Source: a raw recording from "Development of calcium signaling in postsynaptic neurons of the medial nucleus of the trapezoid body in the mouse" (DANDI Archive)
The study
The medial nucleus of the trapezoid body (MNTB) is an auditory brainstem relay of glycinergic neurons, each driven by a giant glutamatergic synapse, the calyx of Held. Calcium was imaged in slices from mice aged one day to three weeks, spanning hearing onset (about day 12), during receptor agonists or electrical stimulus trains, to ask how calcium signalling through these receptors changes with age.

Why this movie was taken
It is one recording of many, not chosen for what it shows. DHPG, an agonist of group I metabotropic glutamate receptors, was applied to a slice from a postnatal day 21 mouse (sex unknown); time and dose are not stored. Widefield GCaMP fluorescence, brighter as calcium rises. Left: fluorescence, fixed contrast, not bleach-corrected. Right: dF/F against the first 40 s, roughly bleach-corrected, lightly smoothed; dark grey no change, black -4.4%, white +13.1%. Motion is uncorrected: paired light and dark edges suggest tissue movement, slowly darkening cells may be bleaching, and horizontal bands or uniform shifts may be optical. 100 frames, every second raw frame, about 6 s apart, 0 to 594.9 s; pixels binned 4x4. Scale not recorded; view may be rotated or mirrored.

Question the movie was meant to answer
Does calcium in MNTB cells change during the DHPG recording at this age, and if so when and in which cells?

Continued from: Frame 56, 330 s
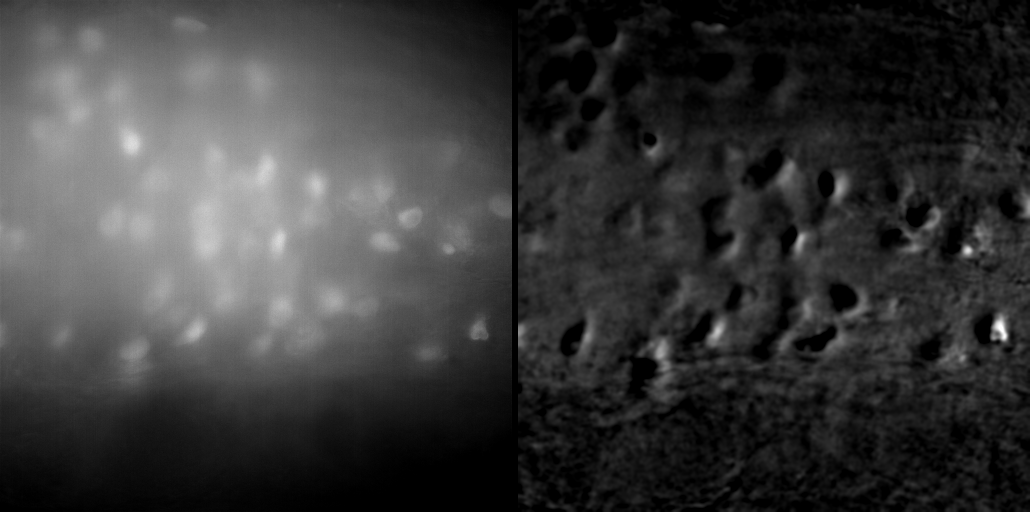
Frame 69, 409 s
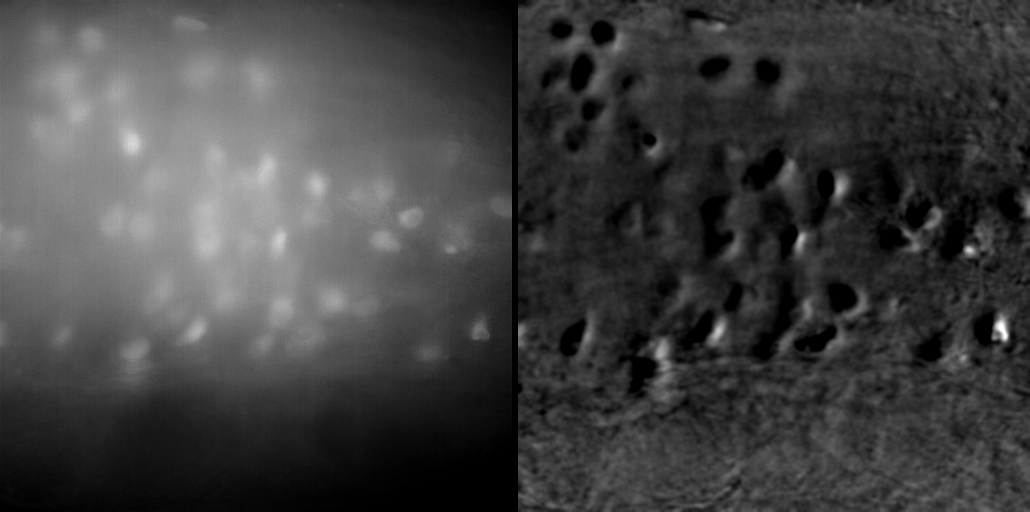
The MNTB neurons still show no identifiable calcium response to DHPG by 409 s. The lower-edge soma with the bright wedge is the best candidate, but it loses about 2% against its surroundings by 367 s and regains it by about 390 s. The small bright spot in the end cluster falls and returns with it. The upper somata do the reverse, recovering by 367 s and then dimming again. Neurons answering an agonist would not mirror each other in this way, so the slice probably moved back in depth and then forward again. The wedge never spreads into its dark side, whereas a calcium plateau should fill the soma; it is now bright enough to reach the top of the dF/F range, so its steady look there is not itself evidence of constant calcium.

The cell-poor tissue and upper margin swing dark at 343, 355 and 391 s and lighter at 337 and 397 s, the 391 s drop being the deepest so far. The nucleus is also dimmest between about 355 and 385 s. These broad changes ignore the cells, so shifting illumination or focus explains them better than glial or neuropil calcium. Weak coupling at day 21 and absent agonist remain indistinguishable.

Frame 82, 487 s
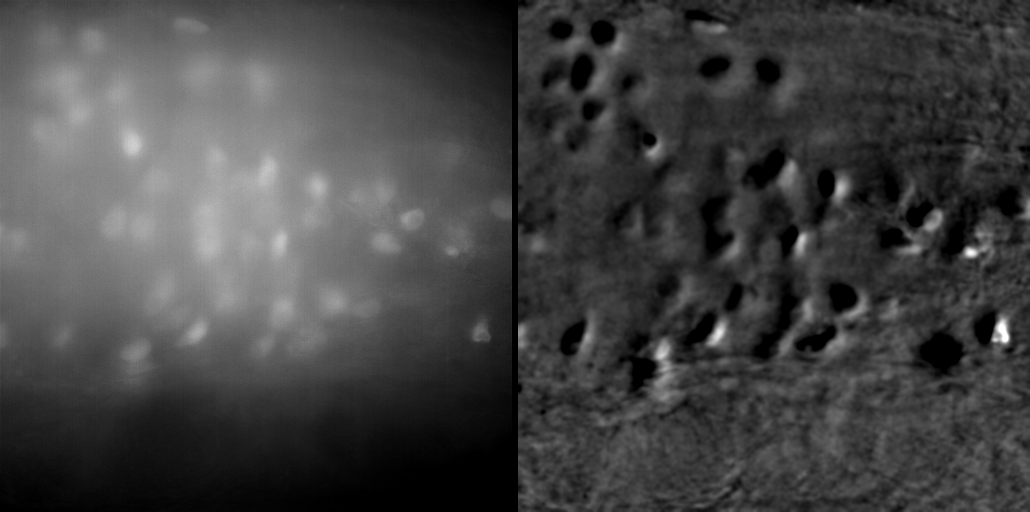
One neuron at the nucleus's lower edge, beside the bright-wedge soma, abruptly loses its GCaMP signal, while the rest of the population still shows no calcium response to DHPG. The cell is a faint soma in raw fluorescence, with a dark side and a grainy light patch in dF/F, and its brightness is steady to 439 s. It then starts to fade at 445 s, has lost more than half its contrast by 451 s and over four fifths by 457 s. By 487 s it cannot be told from its surroundings.

Slice drift or defocus cannot easily do this, because neighbouring somata, including the wedge cell, barely change. Calcium clearance could dim GCaMP, but near-complete, lasting loss in one cell suggests membrane rupture and escape of the indicator, probably from a damaged neuron; in neocortical slices, damaged, dye-permeable neurons are common near the cut surface [PMC11232372]. The soma does not brighten beforehand at this sampling, so calcium overload leading to the failure is not seen. The patch beside it persists to 439 s and vanishes with the cell. Nothing links this isolated loss to mGluR activation.

The cell-poor tissue darkens at 421 and 451 s and recovers within two steps, the familiar optical swing.

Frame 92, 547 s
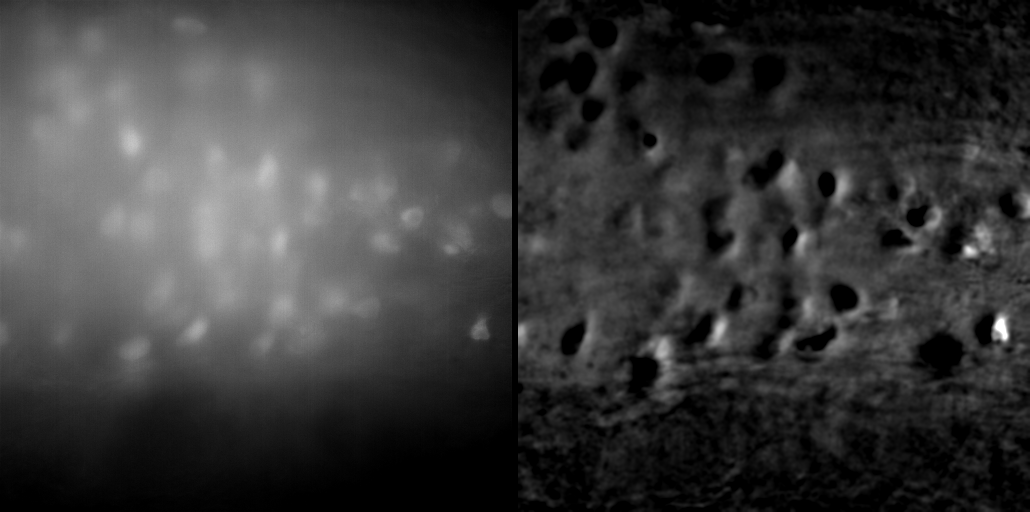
The MNTB neurons still show no calcium response to DHPG by 547 s, and the neuron that lost its GCaMP signal does not recover. Its soma stays fully dark throughout, now for more than 80 s, while its neighbours keep their signal. Lasting loss supports my guess of membrane rupture and escape of the indicator over a passing calcium drop, though rupture itself is not visible.

The optical background is steady from 487 to 541 s, so a sizeable store-release transient or sustained calcium entry should have stood out as filled somata. None appears. The bright-wedge cell keeps its dark side but gains about 2% over its surroundings, and in the end cluster the grainy patch beside the small bright spot becomes more distinct. Over the same minute the upper somata and several mid-nucleus cells lose a similar amount. This is the reciprocal pattern seen near 110 and 320 s, so a further slow drift in depth probably explains it better than spreading calcium.

By 547 s the cell-poor tissue and upper margin darken strongly while mid-nucleus lightens slightly, the familiar optical swing. Weak coupling at day 21 and absent agonist remain indistinguishable.

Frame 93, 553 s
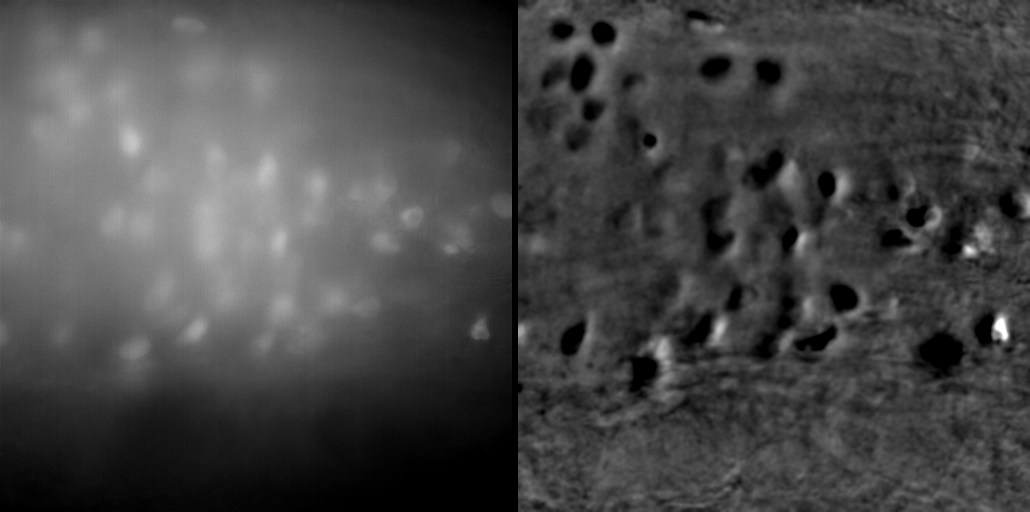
The MNTB neurons still show no calcium response to DHPG from 547 to 553 s. Every soma keeps its dark side and light crescent, the bright-wedge cell and the small bright spot in the end cluster of somata are unchanged, and the neuron that lost its GCaMP signal stays fully dark.

The cell-poor tissue and upper margin return to lighter within this one step, while mid-nucleus stays nearly level. This undoes the drop at 547 s, so that drop was an optical swing and not calcium leaving neurons or glia. The upper somata look smaller and crisper only because their surroundings recovered.

One limit applies to the silence: many somata are now at or below the dF/F floor, so a modest mGluR-driven rise inside them could remain black. Raw fluorescence shows no obvious brightening of those cells either, which argues against a large response but not a small one.

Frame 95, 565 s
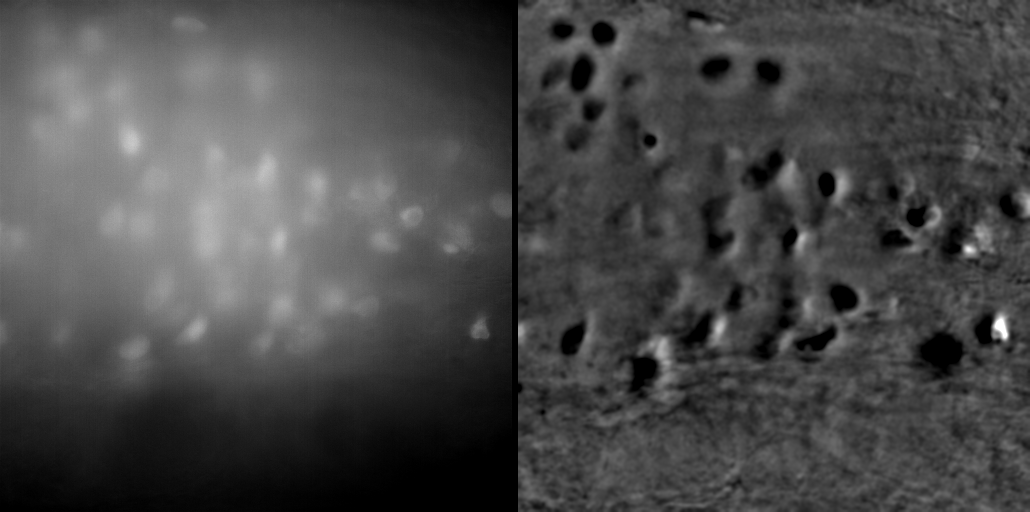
The MNTB neurons still show no calcium response to DHPG from 553 to 565 s. Each soma keeps its dark side and light crescent, the bright-wedge cell and the small bright spot in the end cluster of somata neither grow nor spread, and the neuron that lost its GCaMP signal stays fully dark. The cell-poor tissue and upper margin are nearly steady too, so no large optical swing is masking the cells here.

The one hint of change is in a pair of adjoining dark somata in the upper mid-nucleus, which become slightly less black by 565 s. Calcium rising in them is conceivable, but the shift is small, raw fluorescence shows no matching brightening, and other mid-nucleus dark patches soften a little as well. A slight illumination change probably explains it better. Weak mGluR coupling at day 21 and absent agonist remain indistinguishable.

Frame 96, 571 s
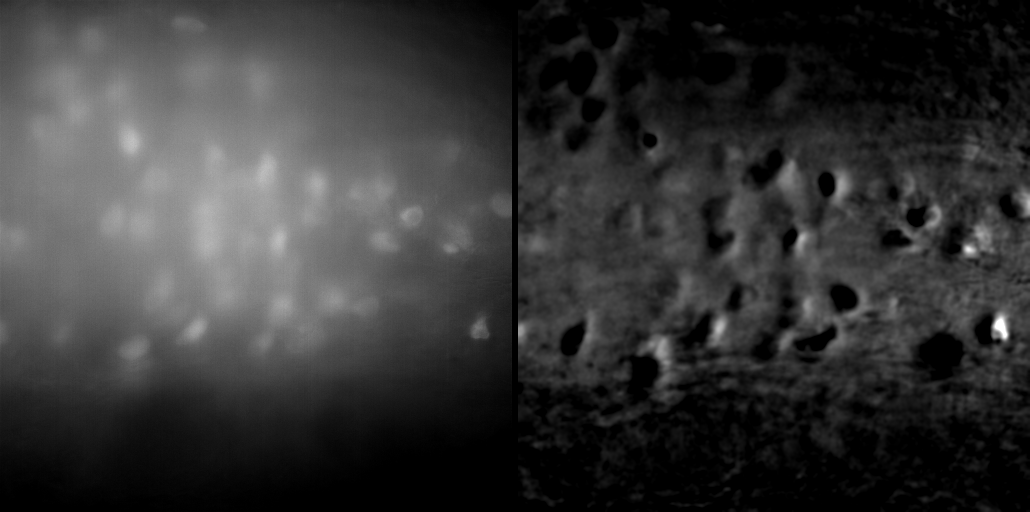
The MNTB neurons still show no calcium response to DHPG from 565 to 571 s. No soma fills with signal: the light crescents, the bright wedge at the lower edge and the small bright spot in the end cluster of somata keep their shapes, and the neuron that lost its GCaMP signal stays dark.

The cell-poor tissue and upper margin fall to near black within this one step, while mid-nucleus dims less. Neurons or glia clearing calcium would not darken most where cells are fewest and fluorescence weakest, and raw fluorescence of the somata barely changes, so this is another, strong, optical swing. The upper somata nearly disappear only because their surroundings sank to the display floor with them, which also makes small rises there undetectable for now.

The adjoining pair in upper mid-nucleus turns fully black again, so its slight lightening at 565 s was probably flicker, not the start of an mGluR response.

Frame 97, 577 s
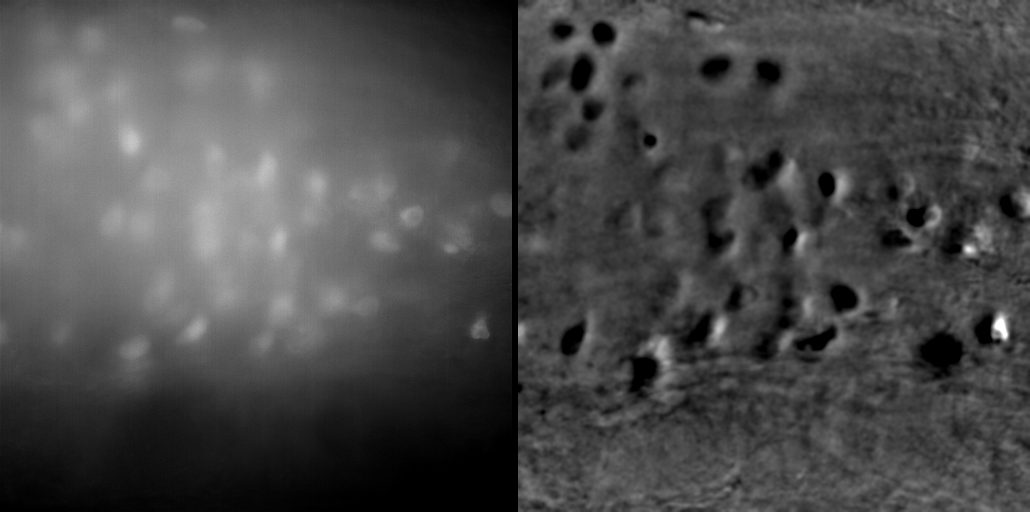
The MNTB neurons still show no calcium response to DHPG from 571 to 577 s. No soma fills with signal: the light crescents, the bright wedge at the lower edge and the small bright spot in the end cluster of somata keep their shapes, and the neuron that lost its GCaMP signal stays fully dark.

The cell-poor tissue and upper margin rebound from near black to mid-grey within this one step, while mid-nucleus stays about level. Neurons or glia loading calcium would not brighten most where cells are fewest, so this is the optical swing reversing. The upper somata reappear as the same discrete dark bodies, so the dark phase left no visible lasting change in them, although a rise confined to that frame would have been missed.

The adjoining pair in upper mid-nucleus becomes slightly less black again, in step with the background, which supports reading its lightening at 565 s as flicker rather than an mGluR response.

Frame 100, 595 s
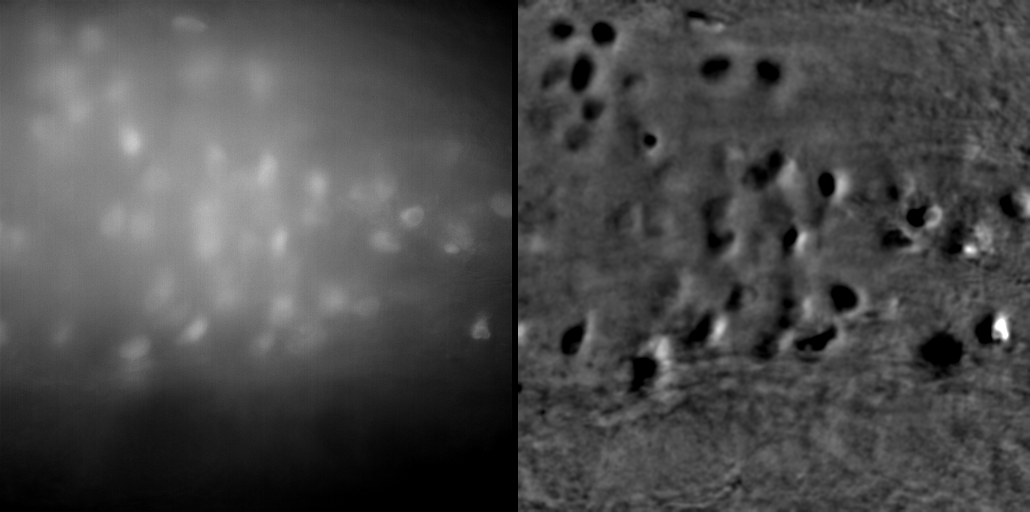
The MNTB neurons end the recording without an identifiable calcium response to DHPG. From 577 to 595 s no soma fills with signal. The light crescents, the bright wedge at the lower edge and the small bright spot in the end cluster of somata hold their shapes, and the neuron that lost its GCaMP signal stays fully dark, now for over two minutes. The cell-poor tissue dims slightly by 583 s and partly recovers, within the usual optical flicker.

Over the whole ten minutes, the only abrupt change confined to one cell is that loss between about 445 and 463 s, probably damage rather than signalling. The other slow changes of cells came as opposites, some brightening as others dimmed, which points to movement in depth. A large, lasting, synchronous rise is therefore unlikely, and so is a clear isolated rise in most visible somata. Signals near 1% or below, or very brief ones, could still be hidden by drift, flicker and somata at the dF/F floor. The silence would fit weak group I mGluR coupling to calcium at day 21, but without a known application time or dose it cannot establish it.

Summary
MNTB principal neurons normally receive fast AMPA-receptor drive from one calyx of Held each and send out timed glycinergic inhibition. DHPG bypasses that drive by activating mGluR1/5, which in other neurons release stored calcium through Gq and IP3 or open cation channels [PMC9265771]; either should brighten whole GCaMP-filled somata. No soma showed this recognisably from 0 to 595 s.

The slice drifted sideways from about 30 s, giving somata paired dark and light sides, and also moved in depth: from about 90 to 114 s, 300 to 330 s and 490 to 540 s, lower-edge and end-cluster cells brightened by up to 4% as upper somata dimmed, with partial reversals near 150 and 367 s. Throughout, abrupt swings strongest in cell-poor tissue (dark at 72, 90, 180, 210, 240, 270, 330, 391, 421, 451, 547 and 571 s, among others, many about 30 s apart) reversed without following cells, so they were optical. The somata farthest from the fibre-bearing edge dimmed lastingly, probably through defocus, displacement or bleaching. One neuron at that edge lost most of its signal between about 445 and 457 s and never recovered, probably through damage.

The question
The movie answers this only partly. I saw no calcium change attributable to DHPG in any identifiable cell. A large, synchronous rise is unlikely, and in nearly all of about fifty measured somata an isolated rise of about 2% over the surroundings, decaying over half a minute, would have stood out from the drift. In another day-21 DHPG recording, single cells do brighten as whole bodies by 2 to 3% for about a minute, at different times; nothing like that appears here. The best candidate is 102 to 120 s, when the wedge cell, the small bright spot in the end cluster and some neighbours brightened. Its spatial pattern returned at 300 to 330 s and reversed at 367 s, so focus drift explains most of it; a shared rise below about half a percent is not excluded. Small or very brief responses could be hidden by drift, optical swings and somata at the dF/F floor. Without application time or dose, silence cannot establish weak coupling at day 21.

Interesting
1. One neuron lost its signal within about 18 s while its neighbours persisted. It did not brighten first, which gives no support to calcium overload before the presumed membrane rupture, though a rise shorter than the sampling would be missed. I am confident of the loss, but not of its cause. Propidium iodide with a calcium-insensitive red marker, with and without DHPG, would test this.

2. One soma near the end cluster looks filled at 0 s but increasingly ring-like, with a dimmer centre, after about 310 s. This could be cytosolic GCaMP around an indicator-poor nucleus coming into focus, or a changing cell; its coincidence with a depth step favours focus. Z-stacks with a nuclear stain before and after would distinguish them.

3. The grainy patch beside the end cluster's bright spot became more distinct by 547 s, as upper somata dimmed. It might be fine processes loading calcium or merely entering focus; I favour focus. Motion-corrected two-photon imaging with a red reference, vehicle, mGluR1/5 blockers and store depletion would test it.

